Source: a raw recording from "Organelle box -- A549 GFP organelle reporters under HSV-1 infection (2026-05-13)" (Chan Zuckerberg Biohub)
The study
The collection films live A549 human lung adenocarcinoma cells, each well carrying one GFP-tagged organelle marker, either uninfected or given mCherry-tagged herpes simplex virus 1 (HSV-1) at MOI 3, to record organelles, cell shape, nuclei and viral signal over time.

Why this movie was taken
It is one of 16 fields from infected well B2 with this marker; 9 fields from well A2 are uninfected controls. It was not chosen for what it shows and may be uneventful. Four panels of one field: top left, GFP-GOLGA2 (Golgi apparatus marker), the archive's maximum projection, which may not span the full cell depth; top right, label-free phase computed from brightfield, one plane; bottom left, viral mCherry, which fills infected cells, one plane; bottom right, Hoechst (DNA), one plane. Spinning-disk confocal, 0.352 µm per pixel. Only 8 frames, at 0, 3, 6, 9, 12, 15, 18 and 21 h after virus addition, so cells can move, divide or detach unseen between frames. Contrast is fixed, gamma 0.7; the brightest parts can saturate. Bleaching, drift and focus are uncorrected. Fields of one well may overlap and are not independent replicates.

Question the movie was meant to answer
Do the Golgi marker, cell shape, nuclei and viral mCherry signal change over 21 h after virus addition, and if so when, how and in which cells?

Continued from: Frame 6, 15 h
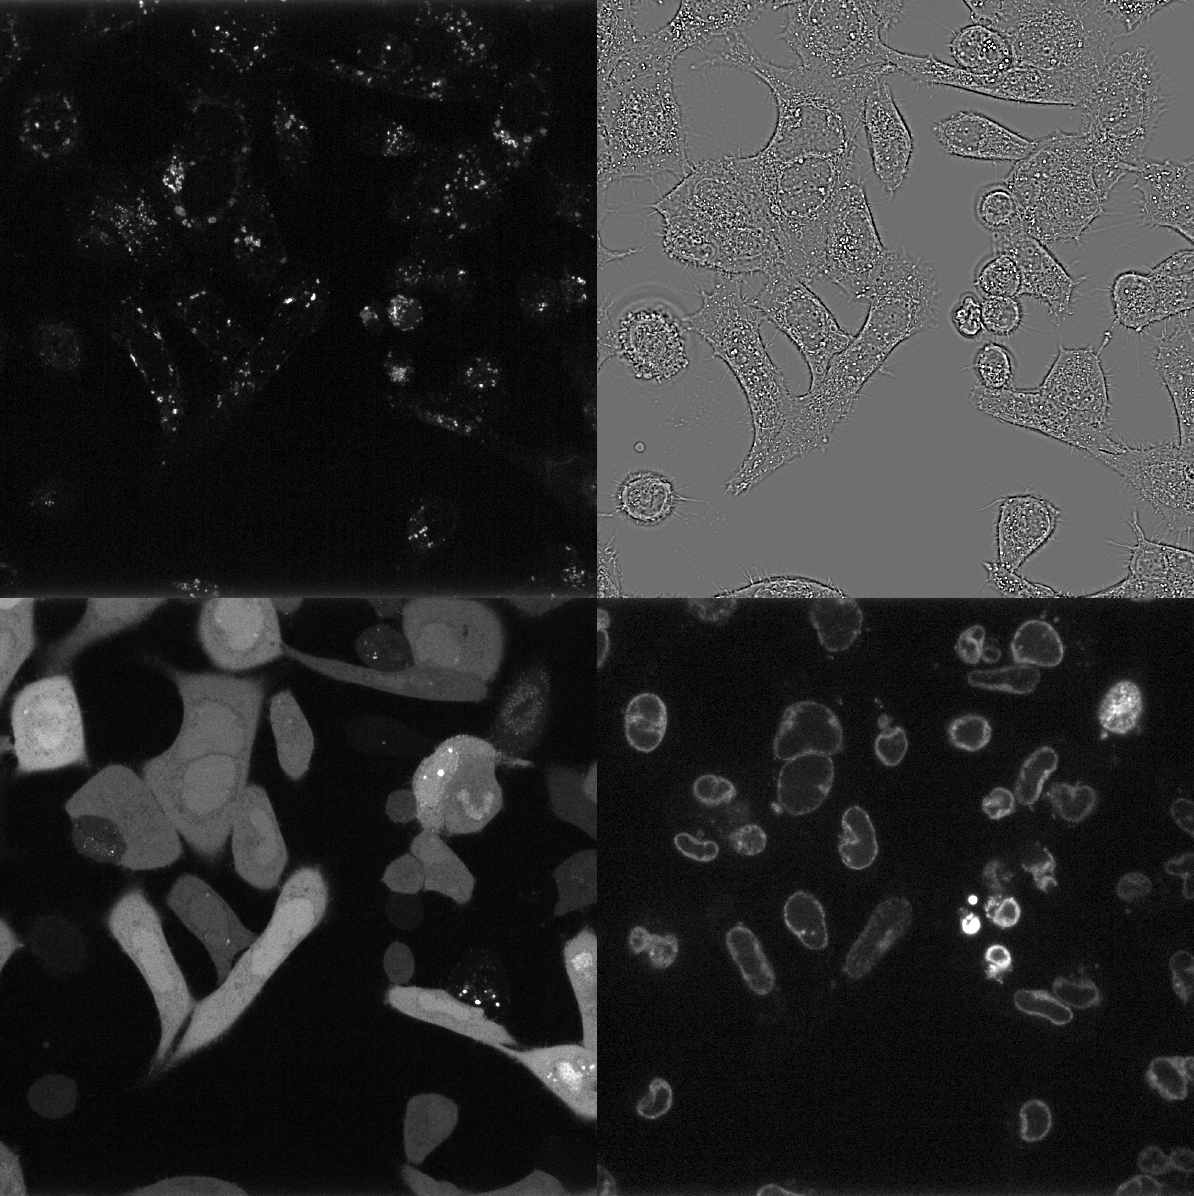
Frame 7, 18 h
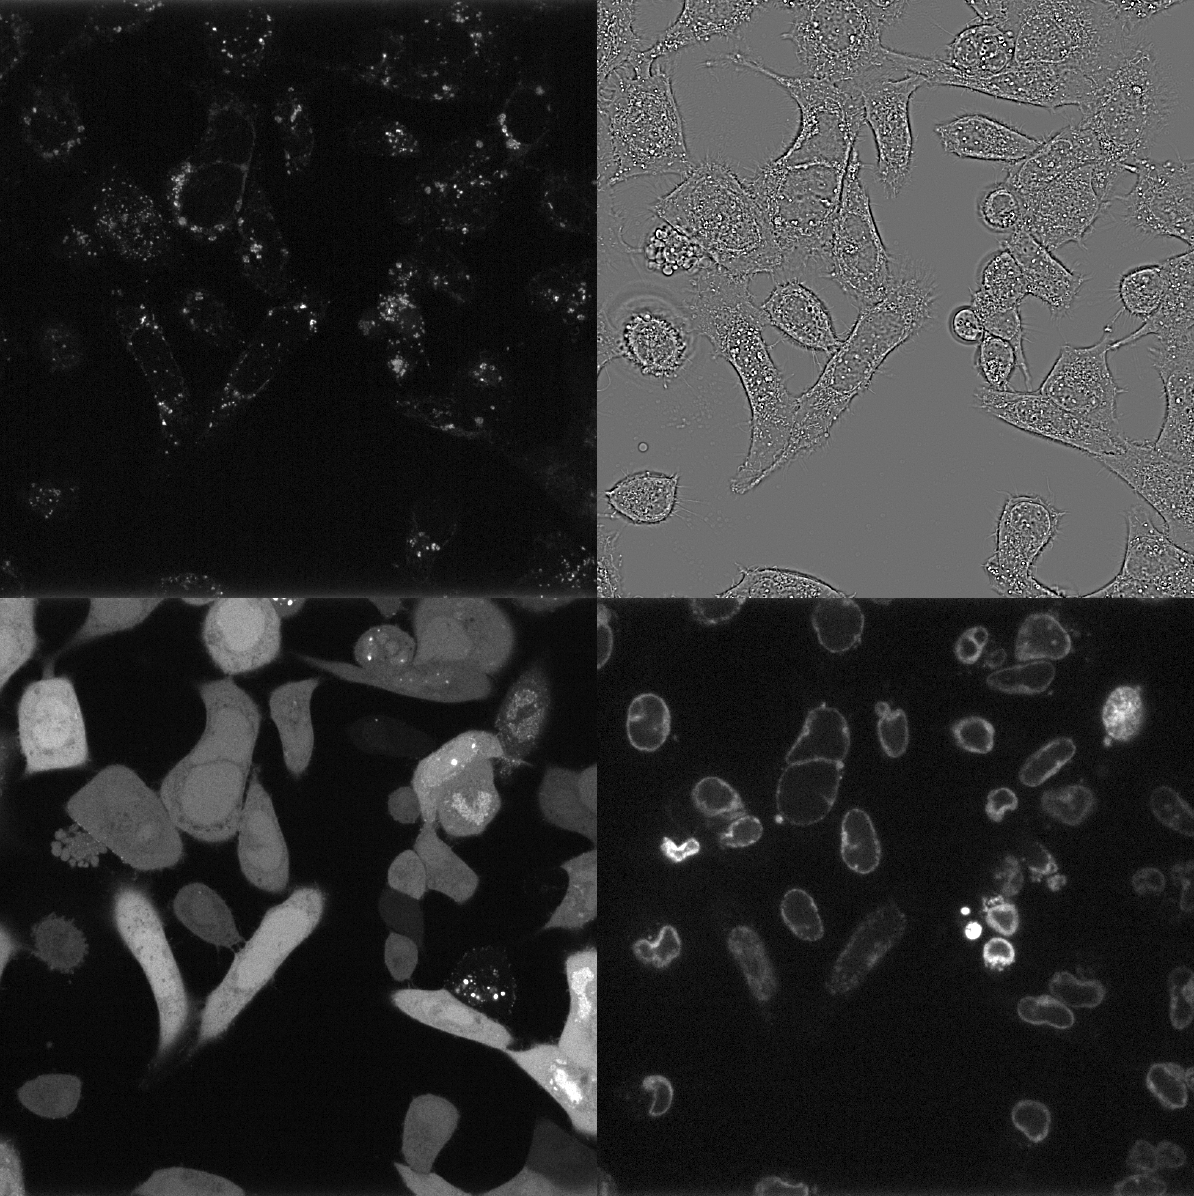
Infection now advances along different paths in neighbouring cells. The dim, rounded cell overlapping its larger, possibly fused neighbour dies: its body breaks into a cluster of blebs and its nucleus condenses brightly, which suggests apoptosis. Its mCherry had risen first, so here death follows viral expression, though that does not prove the virus caused it. The neighbour's two nuclear profiles keep chromatin rims and its cytoplasm stays intact, so death is confined to the one cell.

mCherry keeps rising in late expressors, including the upper-right rounded cell. In several nuclei near the right side it gathers into brighter granular patches, possibly at replication or assembly sites, though the tagged protein is unspecified.

The bright binucleate cell contracts, its enlarged nuclei pressed together, while its GOLGA2 mass spreads as fragments around the lower nucleus. The small cell between the two elongated ones also retracts, leaving thin fibres, whereas a rounded cell at the lower left re-spreads. Adhesion loss is therefore neither uniform nor irreversible. The earlier dying cell by the gap has become a smooth sphere, perhaps from secondary swelling.

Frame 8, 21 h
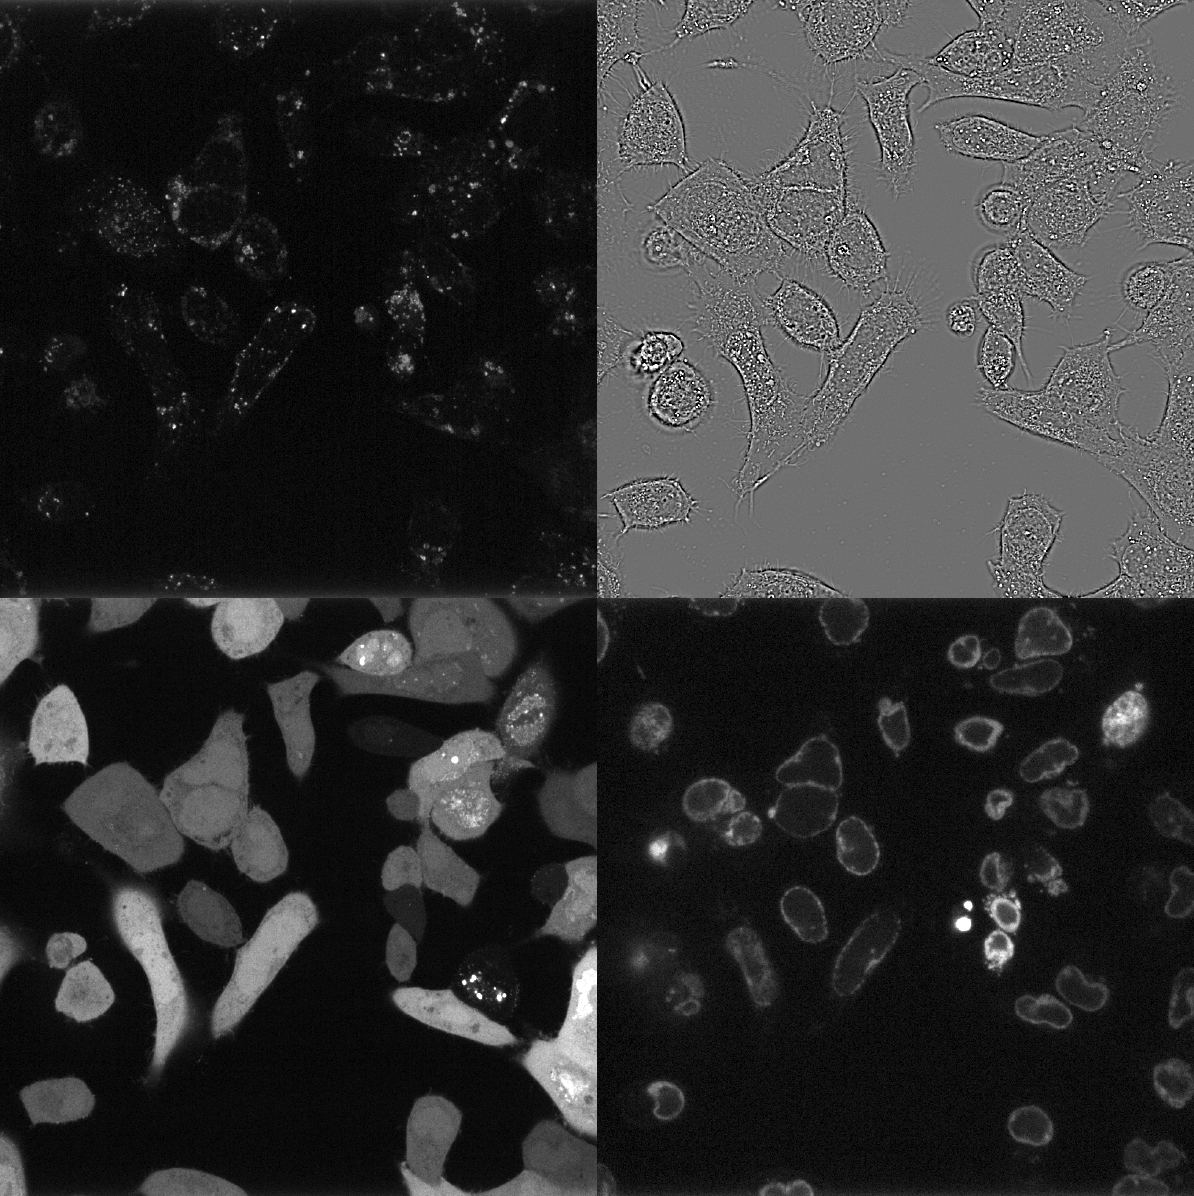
Infection is now mainly consolidating: mCherry is roughly steady in many early expressors, while late ones still climb. The upper-right rounded cell flattens against its neighbour as mCherry brightens and its nuclear puncta give way to broad, bright patches. Enlarging, merging replication compartments would fit, and its re-spreading shows that viral expression can rise without adhesion loss. In the nucleus of the lower cell in the right-hand pair, the compact granular mass spreads more widely.

The blebbed dying cell loses its mCherry while its condensed DNA remains, probably because its membrane has ruptured and soluble protein leaked out, as in secondary necrosis. Below it, two rounded mCherry-positive cells replace the single one; with three hours unseen, arrival is as possible as division, and likelier given the infection.

The upper-left cell and the binucleate cell's right-hand neighbour retract, whereas the two elongated cells stay attached. GOLGA2 remains scattered, with no general return to compact ribbons. Its overall dimming is steeper than in uninfected cells imaged the same way, so bleaching is probably only part of it.

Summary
HSV-1 converts A549 nuclei into viral factories and draws on host secretory membranes for assembly. Here that program advances unevenly. At 0–3 h, most cells hold compact GOLGA2 clusters and show no detectable mCherry, though one Golgi is already ring-like, one cell probably divides and a few have condensed DNA. By 6 h, a few cells express mCherry, many retract, and several nuclei push their DNA to the rim, consistent with expanding replication compartments. From 9 to 15 h, expression strengthens and spreads to more cells, chromatin rims become common, and GOLGA2 clusters break into beads and scattered puncta. Late expressors brighten through 21 h, from slow first infection or secondary spread, while many early ones plateau. Some cells retract, others stay attached or re-spread, and at least two die with condensed DNA, one of them without detectable mCherry. No general return to compact Golgi is seen. One large binucleate cell suggests fusion, but the event was not recorded.

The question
All four features change, and uninfected control fields do not show these changes. mCherry is absent at 0–3 h, visible in a few cells at 6 h, clear in 14 of 33 nuclei at 9 h and in 30 of 32 by 21 h. Chromatin rims appear in about a fifth of nuclei at 6 h and in half to two thirds from 12 h, against at most 8% in three control fields. The larger GOLGA2 objects shrink from about 36 to 6 µm², while in controls they stay near 34–43 µm². Cells cover less of the field (75% falling to 66%), whereas controls spread (57–63% rising to 84–97%) and keep dividing. Here the number of nuclei barely changes and no clear mitosis appears after 3 h, in line with the cell-cycle arrest reported for HSV-1 [PMC5676043]. Infection is therefore the likely cause, and imaging stress or bleaching alone is not. Three-hour gaps prevent firm ordering within cells and leave divisions, fusions and some identities uncertain, and the comparison is one infected well against one control well.

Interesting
1. One upper-right cell keeps clustered GOLGA2 and bright, speckled chromatin at 12 h. As granular nuclear mCherry rises at 15–21 h, its Golgi unwinds into beads along the nucleus, yet no chromatin rim forms. Golgi rearrangement may not need full chromatin displacement, although some uninfected cells also have Golgi strung around the nucleus. Confidence is low to moderate. Frequent imaging with ICP8 staining for replication compartments could test this.

2. A cell beside the bright elongated cell at the lower right has intense mCherry puncta inside its rimmed nucleus at 12–21 h but little diffuse signal, unlike its neighbours. This could be nuclear assembly, aggregation or an altered reporter. The pattern is clear, its meaning is not. Identifying the tagged protein and staining capsids and ICP8 would help.

3. In the binucleate cell, both nuclei swell between 6 and 12 h (about 207 to 330 and 289 to 412 µm²), and mCherry is nearly even around both. Fusion is plausible, but the contour between them at 21 h leaves tight overlap possible. Confidence is low to moderate. Membrane labelling, z-stacks, photobleaching across the pair, or gB-null virus could decide.

